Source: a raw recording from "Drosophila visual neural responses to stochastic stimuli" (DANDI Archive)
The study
The authors image neurons of the motion-detection circuit in the optic lobe of living fruit flies during visual stimulation. They alter ion channel expression in single cell types to ask how the timing of excitatory and inhibitory inputs relates to the speed tuning of motion detection.

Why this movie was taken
It is one of many recordings, not chosen for what it shows, and may be uneventful. It is from a female control fly with no manipulation listed; other flies carry, for example, cacophony calcium channel RNAi in CT1. The inhibitory amacrine cell CT1, an input to T4 cells, expresses GCaMP6f (brighter when calcium rises), imaged by two-photon at 930 nm. The label is CT1_GC6f / CT1_GC6f_Lobula; which optic lobe layer is in view is not certain. There is one fluorescence panel. The clip has 195 frames over 59.69 s, about 0.31 s apart, each averaging 4 raw frames (5069-5848 of 11577), so fast changes are blurred. Times assume 13 Hz (a header says 3 Hz, taken as an error). Smoothing is 1 px, contrast fixed, scale unknown, orientation possibly rotated or mirrored. Frames appear already motion-corrected; margins or jumps may remain. Stripes or uniform flicker are probably stray stimulus light. The stimulus during this clip is not stored.

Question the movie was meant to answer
How does calcium in CT1 vary over time, and where, in a control fly during a visual stimulus session?

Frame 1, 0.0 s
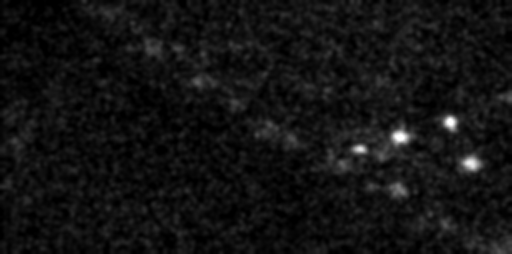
CT1 is a single giant GABAergic amacrine cell that, in each optic lobe, sends one small terminal into nearly every visual column, in medulla layer 10 beside T4 dendrites and in lobula layer 1 beside T5 dendrites. Other work shows that thin connecting neurites isolate these terminals electrically, so each behaves almost as its own local unit, with medulla terminals preferring light increments and lobula terminals light decrements. Depolarization opens voltage-gated calcium channels, calcium promotes GABA release, and the resulting inhibition helps set the direction and speed tuning of T4 and T5. In this control fly the channels are unmanipulated, so the recording probes the normal calcium timing that knockdown flies are compared with.

At the start, most of CT1 in this plane reports little calcium: a dim, broken chain of patches, probably neighbouring columnar terminals in one layer, barely rises above background. Four compact spots near one end of that chain are far brighter, with a weaker fifth nearby. They may be terminals high in calcium, but dense GCaMP6f, a neurite crossing the plane, or autofluorescent material would look alike in one frame. Independent changes in brightness would favour local calcium signals; steady brightness would leave these alternatives open.

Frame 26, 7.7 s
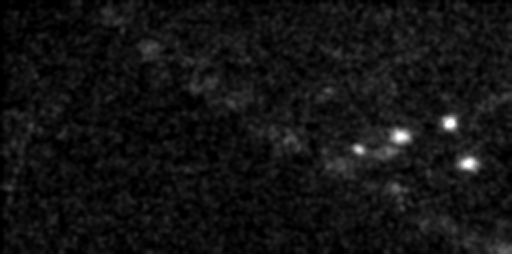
CT1's putative terminal layer probably responds to the stimulus in this stretch. Its patches brighten together at 1.2–1.5 s, by roughly 40%, again at 4.3 s and from 5.2 to 6.2 s, then drop back within 0.3 s to their starting level by 6.5 s. Dark tissue around them flickers from about 1 to 6 s and then quiets, probably stray stimulus light, so these terminals seem to gain calcium while the screen is active and lose it when it stops. Stray light alone would add to everything equally, yet at 1.2–1.5 and 5.2–6.2 s the three largest spots do not rise with the layer. The 4.3 s peak is less clean, because those spots brighten a little too.

The four bright spots persist at nearly constant strength. GCaMP6f signals usually fade within about a second once calcium falls, so these spots reflect sustained calcium or a source that hardly depends on it. The smallest dims at 6.5 s and recovers by 7.7 s, but it fluctuates this much throughout, as small changes of focus could make it do. The patches continue past the bright spots, so those spots lie beside the terminal layer rather than at its end, which makes thicker CT1 neurites or autofluorescent material more likely.

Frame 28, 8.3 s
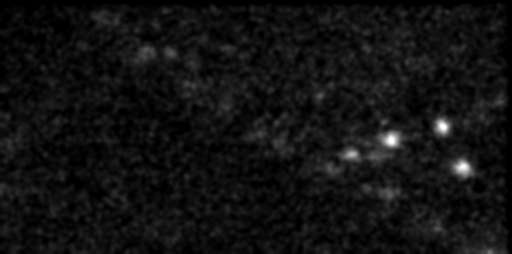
CT1 gives no convincing calcium response here; instead, the tissue itself has probably moved. All four bright spots and the fainter patches shift together in one direction by 8.3 s, whereas calcium entering individual terminals would brighten them in place. The spots also broaden and change outline, and the smallest becomes paler. Movement during frame averaging, or a slight change in depth, could explain this without calcium falling. A living fly's brain often shifts when the animal moves its muscles or gut, but nothing here identifies the cause.

A second small spot beside the far patch of the putative terminal layer is distinct at 8.0 and 8.3 s, having been faint at 7.7 s. It was already distinct at 7.1 s, so it is probably a standing structure, a terminal or neurite slipping in and out of focus, rather than a new calcium rise.

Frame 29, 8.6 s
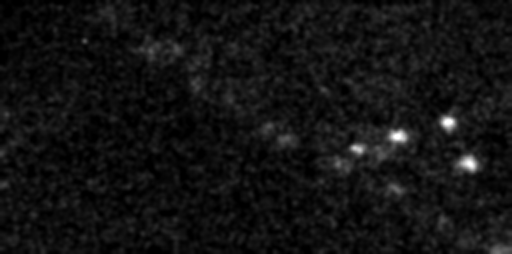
CT1 still shows no clear calcium response; the tissue is moving back toward where it was. From 8.3 to 8.6 s the four bright spots keep their spacing and return together by most of the distance they had moved, and the dim patches of the putative terminal layer go with them. A rigid excursion and return within about half a second fits a brief brain movement that motion correction did not fully remove, not calcium entering separate terminals.

The smallest spot regains contrast while its three neighbours stay bright. Because this happens during the return, a change in focus or less motion blur probably explains its earlier paling better than a calcium dip. The second spot by the far patch loses its compact outline and merges into a diffuse glow, as a structure leaving focus would. Two patches midway along the layer look slightly more distinct, but one noisy frame cannot establish local activity.

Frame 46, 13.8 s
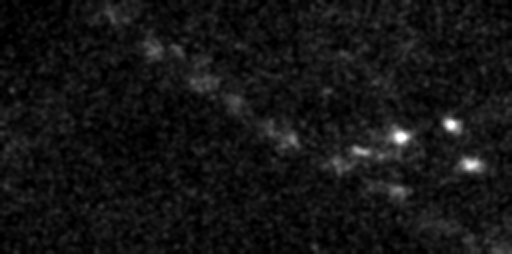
CT1's putative terminal layer shows a second shared calcium rise, about ten seconds after the first. Its patches are low from 8.9 to 9.8 s, stand out along most of the chain at 12.0–12.3 s, sink back at 12.9 s and return by 13.8 s, about 40% above their resting level. The dark tissue starts to flicker again near 11 s after some five quiet seconds, so the rise again accompanies what is probably stray stimulus light. Many columns were probably driven together, and the dip within the episode is slow enough for GCaMP6f to follow, as if the drive itself fluctuated.

The three largest spots stay strong without following the layer, which argues against a general change of brightness or focus. Depth change is not excluded: the smallest spot is compact and bright at 10.5 s, when the layer is dim, but paler at 12.0 s and drawn out at 13.8 s, when the layer is clear. The lasting brightness of the other spots still suggests neurites or autofluorescent material more than responding terminals.

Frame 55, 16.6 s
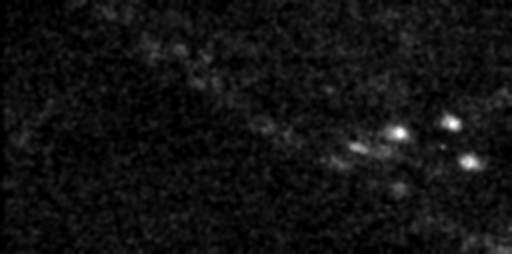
CT1's putative terminal layer returns to its dim state, ending the shared calcium rise. Its patches are still readable from 14.2 to 15.1 s, weaken by 15.4–15.7 s, partly recover at 16.0 s and are faint again at 16.6 s. The background flicker dies away near 16–17 s, so the terminals probably lost their visual drive at about this time. The uneven decline over about 2 s is slower than GCaMP6f's own decay, implying that calcium itself fell gradually or was briefly renewed before the end.

The smallest spot switches between compact and drawn-out from frame to frame, which fits residual tissue movement better than calcium. It no longer trades off with the layer: it is compact at 16.0 s with the patches visible, and drawn out at 16.6 s with them faint. That weakens a simple tilted-plane account without excluding depth change. The three larger spots stay bright while the layer fades, so they still do not behave like terminals sharing its signal.

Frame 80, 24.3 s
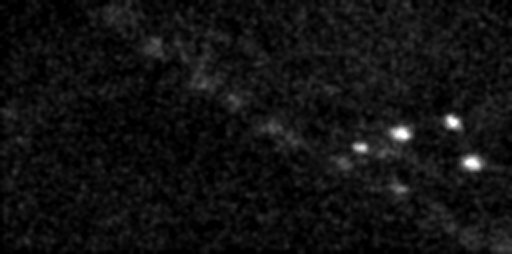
CT1's putative terminal layer rests and then rises together a third time, again about ten seconds after the last. It stays low from 16.9 to 21.2 s, while the background is quiet, becomes more readable from 21.5 s as the background flicker resumes, and peaks at 23.7 s, about 40% above rest, before slipping back by 24.3 s. The repetition in step with probable stray stimulus light favours visually driven calcium entry in many columns over a slow depth drift. Most patches take part together, so single columns cannot be told apart as independent here.

The three largest spots remain bright throughout, now for about 24 s, which fits a standing source better than terminals following a changing stimulus. A faint strand repeatedly appears between the smallest spot and its nearest large neighbour, clearest at 17.8 and from 20.3 to 23.1 s, then weaker at 24.3 s. It may be a CT1 neurite running partly in the plane. That modestly favours neurites over autofluorescent material for those two spots, although an out-of-focus terminal between them could also look like this.

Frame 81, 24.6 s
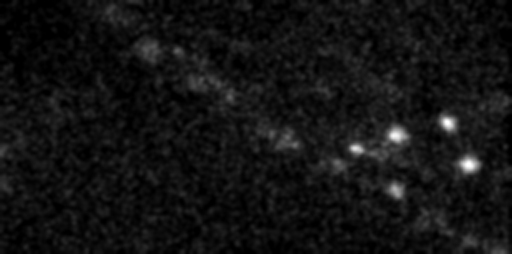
CT1 probably shows tissue movement here rather than a calcium response. All four bright spots and the weaker fifth shift together by a similar small step within 0.3 s, keeping their spacing. The fifth becomes clearly brighter and fuller, the first time one spot stands out this way. A local calcium rise in a CT1 terminal could be that fast, but the coincidence with the shift makes a structure moving into focus more likely. If calcium caused it, it should fade in place once the tissue settles.

The putative terminal layer supports a depth change: one midway patch brightens on the side nearer the bright spots, against the direction of the shift, as if a slightly different section of the terminals were being sampled. Local activity could also do this, within the noise. The faint strand from the smallest spot is clearer and now seems to join it, which modestly strengthens the neurite reading for that spot.

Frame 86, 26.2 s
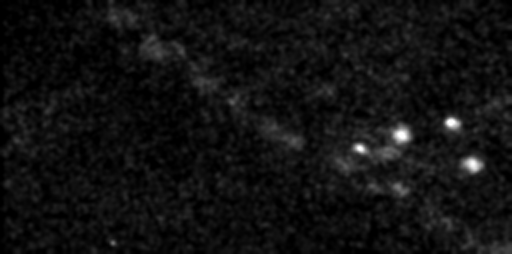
CT1 gives no secure calcium response here. The fifth spot loses most of its extra brightness by 24.9 s, with its position almost unchanged, and stays weaker through 26.2 s. I said fading in place would favour calcium, but that test now looks too simple: two large spots pale and the layer blurs in the same frame, so motion or a depth change could cause the drop. The large spots recover by 25.2 s while the fifth does not, so a brief calcium rise in one terminal remains possible.

The putative terminal layer is weak from 24.9 to 25.5 s and more continuous at 26.2 s, but as the whole field shifts again, this probably reflects a new focal section as much as shared calcium.

The strand runs into the smallest spot through 25.8 s, then looks separate as the tissue shifts. Its persistence strengthens the case for a CT1 neurite slanting through the plane.

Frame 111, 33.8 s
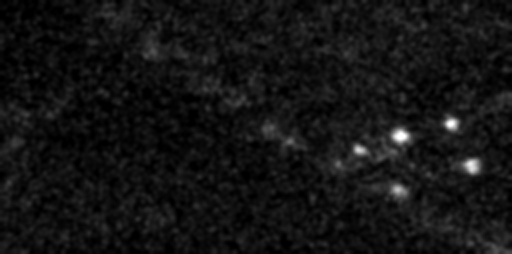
CT1's fifth spot and its putative terminal layer gain calcium together, the fourth rise at about ten-second spacing. The layer is low from 28.0 to 31.4 s, while the background is quiet, then brightens within 0.3 s at 31.7 s as the background flicker returns, peaks at 32.3 s and stays raised to 33.5 s. The patches nearest the bright spots take part from the first frame, the far ones slightly later. The fifth spot climbs from a faint 28.9–31.4 s level to about twice that by 32.0–33.8 s.

The field hardly shifts between 31.7 and 33.5 s, and the three largest spots do not brighten with either, so movement explains this poorly. The fifth spot also sits in line with the chain of patches. It is therefore probably a CT1 terminal of the same layer whose column was driven unusually strongly, and depth change is a weaker alternative. The three large spots remain bright, still favouring a standing source. The strand near the smallest spot persists, supporting a stable CT1 process.

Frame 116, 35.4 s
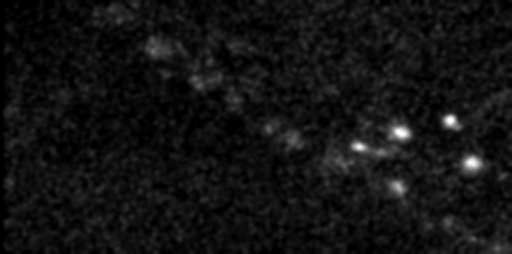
CT1's terminals probably remain under visual drive, with calcium fluctuating around a raised level rather than starting a new rise. The background flicker continues. The putative terminal layer dips briefly at 34.5 s, gains contrast at 34.8–35.1 s and stands out along most of the chain at 35.4 s. A wavering of this kind within an episode could follow a changing stimulus, though the stimulus itself is unknown. The three largest spots stay bright without a matching rise.

The fifth spot stays well above its level before this episode; it is weaker at 34.5 s and strong again by 34.8 s. Its calcium is probably sustained, as in a terminal whose column keeps receiving drive. Because the layer and the smallest spot also pale at 34.5 s, when the tissue drifts slightly, part of that one-frame dip may be motion or focus, and the blank margin at 35.4 s indicates a correction for movement. The strand meets the smallest spot again at 35.4 s, consistent with a CT1 neurite slipping in and out of the plane.

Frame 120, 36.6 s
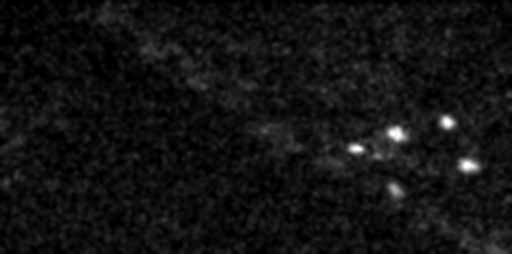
CT1's putative terminal layer stays readable through 36.3 s and then looks faint in the single frame at 36.6 s. Calcium could be falling as visual drive wanes, since the background flicker that marks probable stray stimulus light weakens around now. That frame cannot carry the reading alone, however: the whole field shifts in it, and a correction margin is present, so a different section of the terminals or motion blur could dim the patches as much as calcium clearance would.

The fifth spot stays raised, strongest at 36.0 s, and still stands above its earlier faint level at 36.6 s. A terminal in which calcium remains high while the layer frame dims suggests that drive has not fully ended. The three largest spots stay bright and again ignore the layer. The strand by the smallest spot breaks up, ending as a separate fleck, as a slanting CT1 neurite leaving focus would.

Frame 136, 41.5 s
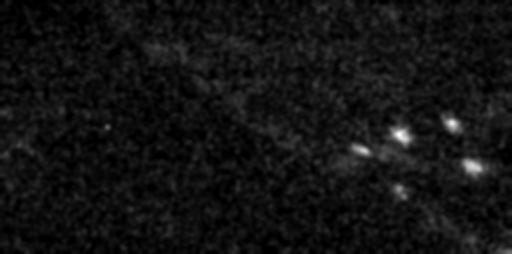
CT1's putative terminal layer ends its long active episode and rests. The patches stand out once more at 37.2 s, fade through 37.5–37.8 s as the background flicker stops, and stay low to 41.5 s. The terminals probably lost their visual drive near 37 s and cleared calcium within about a second, as in the earlier episodes. A brief gain at 40.0 s lasts one frame and may be noise.

The fifth spot falls back by 38.5 s, then rises again between 39.4 and 40.3 s, while the layer is mostly low and the background quiet, and declines by 41.5 s. If calcium caused this, it was local to one CT1 terminal and not tied to the shared drive; a small focus change is an alternative, since the smallest spot brightens at 40.3 s too. By 41.5 s most spots look stretched along a similar diagonal, so blur may contribute to the layer's faintness. At 38.2 s the strand seems to reach past its large neighbour, which fits a long CT1 neurite partly in the plane.

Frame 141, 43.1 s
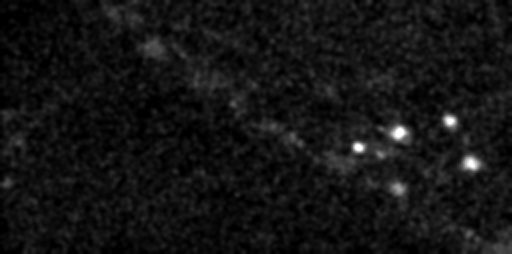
CT1's putative terminal layer may be starting another shared calcium rise, but it is still weak. The background flicker returns near 41.6 s, about ten seconds after its last onset, and the patches then become slightly more readable, soften around 42.8 s and are clearer along the chain at 43.1 s. Their faintness at 41.5 s was probably at least partly motion blur, because they return by 41.8 s in the same step that the stretched bright spots tighten. When the smallest spot is rounder and brighter at 43.1 s, steadier tissue or better focus could also add to the gain, so visual drive is likely but not secure here.

The fifth spot is diffuse at 42.8 s and clearly brighter and more compact at 43.1 s, again alongside the sharpening of the smallest spot, so a calcium rise in that terminal and a better focus cannot be separated. The strand seems to curve from the smallest spot toward its large neighbour at 42.8 s, then leaves a separate fleck, as a bending CT1 neurite slipping through the plane might.

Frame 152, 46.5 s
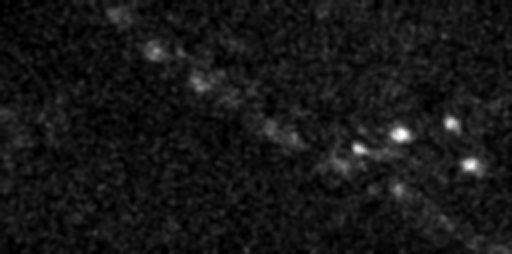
CT1's putative terminal layer undergoes its fifth shared calcium rise at about ten-second spacing, and the clearest since the opening seconds. Its patches brighten briefly at 43.4 s, stay modest to 45.2 s, then jump within 0.3 s to about 65% above rest at 45.5–45.8 s, most strongly far from the bright spots. They dip at 46.2 s and return at 46.5 s. The background flickers throughout, so common visual drive opening calcium channels in separate terminals is the likely cause, and the double peak suggests that the drive varied within the episode.

Blur does not explain this: the bright spots have already tightened at 45.2 s, when the layer is only modestly visible, and the layer is strong at 46.5 s even though the smallest spot and one large spot pale and lose shape. That paling means a small depth change is not excluded for the second peak. The fifth spot rises with the first peak, to 45.8 s, and has weakened by 46.5 s while the far patches stay bright, as separately driven columns of one layer could.

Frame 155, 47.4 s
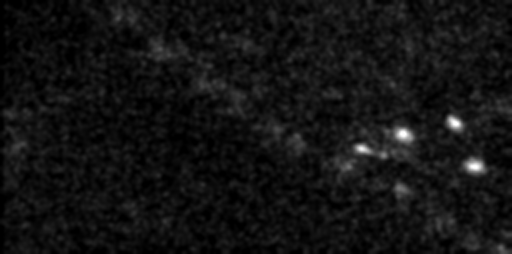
CT1's putative terminal layer loses the signal it had gained, ending the shared calcium rise. The chain is still strong at 46.8 s, fades at 47.1 s and is a faint, broken band by 47.4 s, the far and near patches dimming over the same frames. The background flicker stops at about the same time, so the terminals probably lost their common visual drive, with calcium entry falling and pumps clearing what remained. The fall takes well under a second once it starts, which GCaMP6f can follow.

Motion explains this less well than several earlier dim frames: the large spots barely move and stay sharp through 47.1 s, when part of the decline has already happened. Only at 47.4 s does the field shift and the spots lengthen, so blur may exaggerate the last step. Depth change is not excluded, because the strand sharpens into a thin process with a small swelling as the layer fades, although over the recording so far the strand has not consistently followed the layer's signal.

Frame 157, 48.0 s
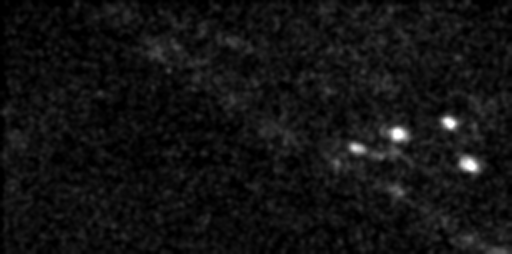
CT1's putative terminal layer stays in its low state, which strengthens the case that the decline after 46.5 s was a real fall in calcium. The bright spots smear and mottle at 47.7 s as the tissue moves, but by 48.0 s the three large ones are compact and strong again while the layer's patches are as faint as before or fainter. If blur had hidden the layer, its patches should have come back with the spots, as they did at 41.8 s. Blur therefore probably added less to the last step of that fade than I allowed. The terminals have probably returned to a low resting calcium level.

Depth change remains possible: the spots settle in a slightly shifted position, the smallest stays paler than its large neighbours, and the strand's small swelling dissolves into a diffuse trail toward the nearest large spot, as a slanting CT1 neurite changing section might. The fifth spot stays weak, with no local response.

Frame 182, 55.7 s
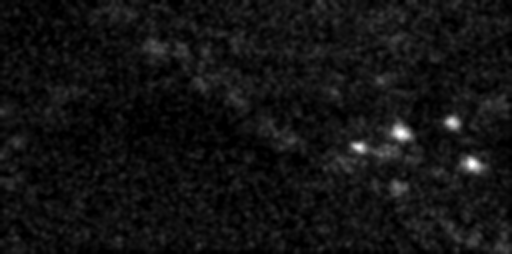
CT1's putative terminal layer rests and then shows only a weak response when the background flicker returns. It is at its lowest from 48.3 to 50.2 s, apart from a single brighter frame at 50.5 s, while the background is quiet. From about 51.7 s the flicker resumes on its ten-second schedule and the patches become slightly more readable, about 15% above rest on average, with one brief peak at 53.5 s. Calcium entry in many terminals is probably being driven again, but much less than around 46 s. The stimulus may be less effective this time, or a slow drift in depth may have moved part of the layer out of focus, since its resting brightness has also fallen by about a fifth since the start.

The fifth spot is drawn out at 49.2 s, a little stronger at 52.0 s and again at 53.5 s, then weak, so it rises modestly with the layer. A thin line at 51.7 s continues the strand beyond the nearest large spot and supports a long neurite there. The three largest spots remain bright, now for nearly 56 s, still fitting a standing source.

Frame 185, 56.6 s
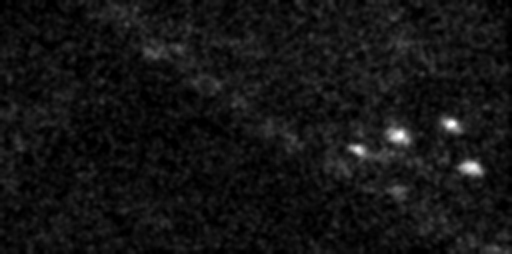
CT1's putative terminal layer stays low, with no shared calcium rise across this second of consecutive frames; the patches remain faint and uneven, varying little beyond the noise. The background still flickers, so the stimulus has probably not ended, and the terminals are probably near resting calcium because they are driven too weakly for GCaMP6f to report.

What changes is more likely the tissue's position. The strand forms a thin process with a small swelling at 56.0 s, is reduced to flecks beside the still-bright smallest spot at 56.3 s, and returns as a diffuse trail at 56.6 s. Losing and regaining signal within about 0.6 s is fast for GCaMP6f decay, so a slanting CT1 neurite moving through focus fits better than calcium. The fifth spot pales and lengthens while the field drifts slightly, and the large spots change outline by 56.6 s, so it offers no clear local response either.

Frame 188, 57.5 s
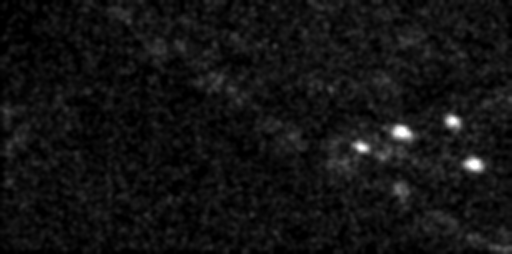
CT1's putative terminal layer remains in its low state, so its terminals probably stay near resting calcium. The bright spots are more compact and intense by 57.5 s than at 56.6 s, yet the layer's patches stay faint and uneven, with only a slight, noise-level gain midway along the chain. As after the fade at 47 s, sharper tissue without a brighter layer argues that blur is not hiding a shared response, though a different depth still could.

The strand again changes with the tissue's small drift. It curves from near the smallest spot toward the nearest large one at 56.9 s, is a short tail on the smallest spot at 57.2 s, and is a separate diffuse patch by 57.5 s. A CT1 neurite slanting through the focal plane still fits best. The fifth spot changes from broad to small to drawn out without a steady gain, so it gives no evidence of local calcium entry.

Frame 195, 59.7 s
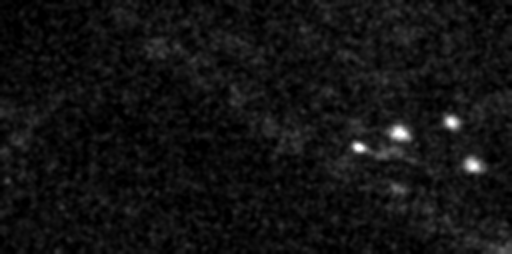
CT1's putative terminal layer rests until the clip ends. Its patches nearest the bright spots, and a faint trail beyond the fifth spot, become slightly more readable at 58.2–59.1 s, then sink back by 59.4–59.7 s, a change within the noise. The background flicker has stopped since about 57 s, so the terminals probably have little visual drive and stay near resting calcium.

The strand ends as a thin process running from the smallest spot past its nearest large neighbour, after nearly disappearing at 59.4 s. Regaining that length within 0.3 s as the spots change outline suggests a long CT1 neurite returning to focus, although fast calcium entry is possible. The fifth spot stays weak. The three largest spots remain bright for the whole minute and never follow the flicker, so a standing source fits them better than stimulus-following terminals. The layer instead rose in each of the six flickering episodes, about ten seconds apart, which ties its fluctuations to vision indirectly, although what the fly saw is not recorded.

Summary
CT1 is one giant GABAergic amacrine cell whose columnar terminals work as nearly separate units, as other studies show, with ON responses in the medulla and OFF responses in the lobula (PMC7069908). Depolarization opens calcium channels in each terminal, and the resulting GABA release shapes T4 and T5 motion tuning. In this control fly, a chain of dim patches, probably terminals in one layer, gains signal together about every ten seconds, for roughly five seconds at a time: near 1–6, 11–16, 21–26, 31–37, 42–47 and, weakly, 52–57 s. The dark background flickers on the same schedule, probably stray stimulus light, so the rises are probably visual responses. The fifth spot lies on the chain and rises with it, most strongly at 32–36 s, so it is probably another terminal. Three large spots beside the chain stay bright throughout without following it and resemble a standing source, such as thick neurites or autofluorescent material. A strand by the smallest spot comes and goes, probably as a CT1 neurite moves through focus. Residual tissue movement, clearest at 8.0–8.6 and 24.6 s, limits single-frame readings.

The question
The movie answers this partly. Calcium in CT1 probably varies as repeated, shared episodes along the putative terminal layer, in step with the stimulus. Averaged over each episode the layer is about 15–25% above the pauses between them, with brief peaks of about 40–65% (4.3, 13.8, 23.7, 32.3 and 45.5 s). The patches far from the bright spots gain about 25–40%, the nearer ones 10–15%. The 45.8 and 48.0 s frames show a high and a low state. The large spots, the smallest spot and the strand show no such change, and neither the tissue's position nor the spots' widths follow the ten-second cycle, so movement and focus are unlikely to produce it. What was shown is not stored, so polarity, speed tuning and exact latency cannot be read, and the medulla or lobula identity of the layer remains unsettled. Faster responses would be blurred.

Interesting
1. Patches along the layer rise together although the terminals are thought to be electrically isolated; a wide stimulus reaching many columns would do this. Confidence in the stimulus-locked rise is fairly high, in its visual cause moderate. Record the stimulus timing, then drive single columns and the whole field while imaging a calcium-insensitive red marker in CT1.

2. Columns are not driven equally. The fifth spot roughly doubles in the fourth episode but rises modestly in the others, while the far patches lead in the fifth. The stimulus may reach different columns each time, or the layer may tilt through the focal plane. Confidence is low to moderate. Map receptive fields and repeat across several depths.

3. The response is weakest in the last episode, and the layer's resting brightness falls by about a fifth over the minute while the smallest spot brightens by about a quarter. Slow depth drift would explain both; adaptation or bleaching would not explain the brightening. Confidence is low. Repeat with active depth correction.

4. The three large spots stay bright for a minute without following the layer. They could be CT1 neurites with steady calcium or dense indicator, or autofluorescent material. I am fairly sure of their persistence, but not of their identity. Image flies lacking GCaMP, trace the spots and strand in a z-stack with a membrane marker, and compare excitation at a wavelength where GCaMP is less calcium-sensitive.

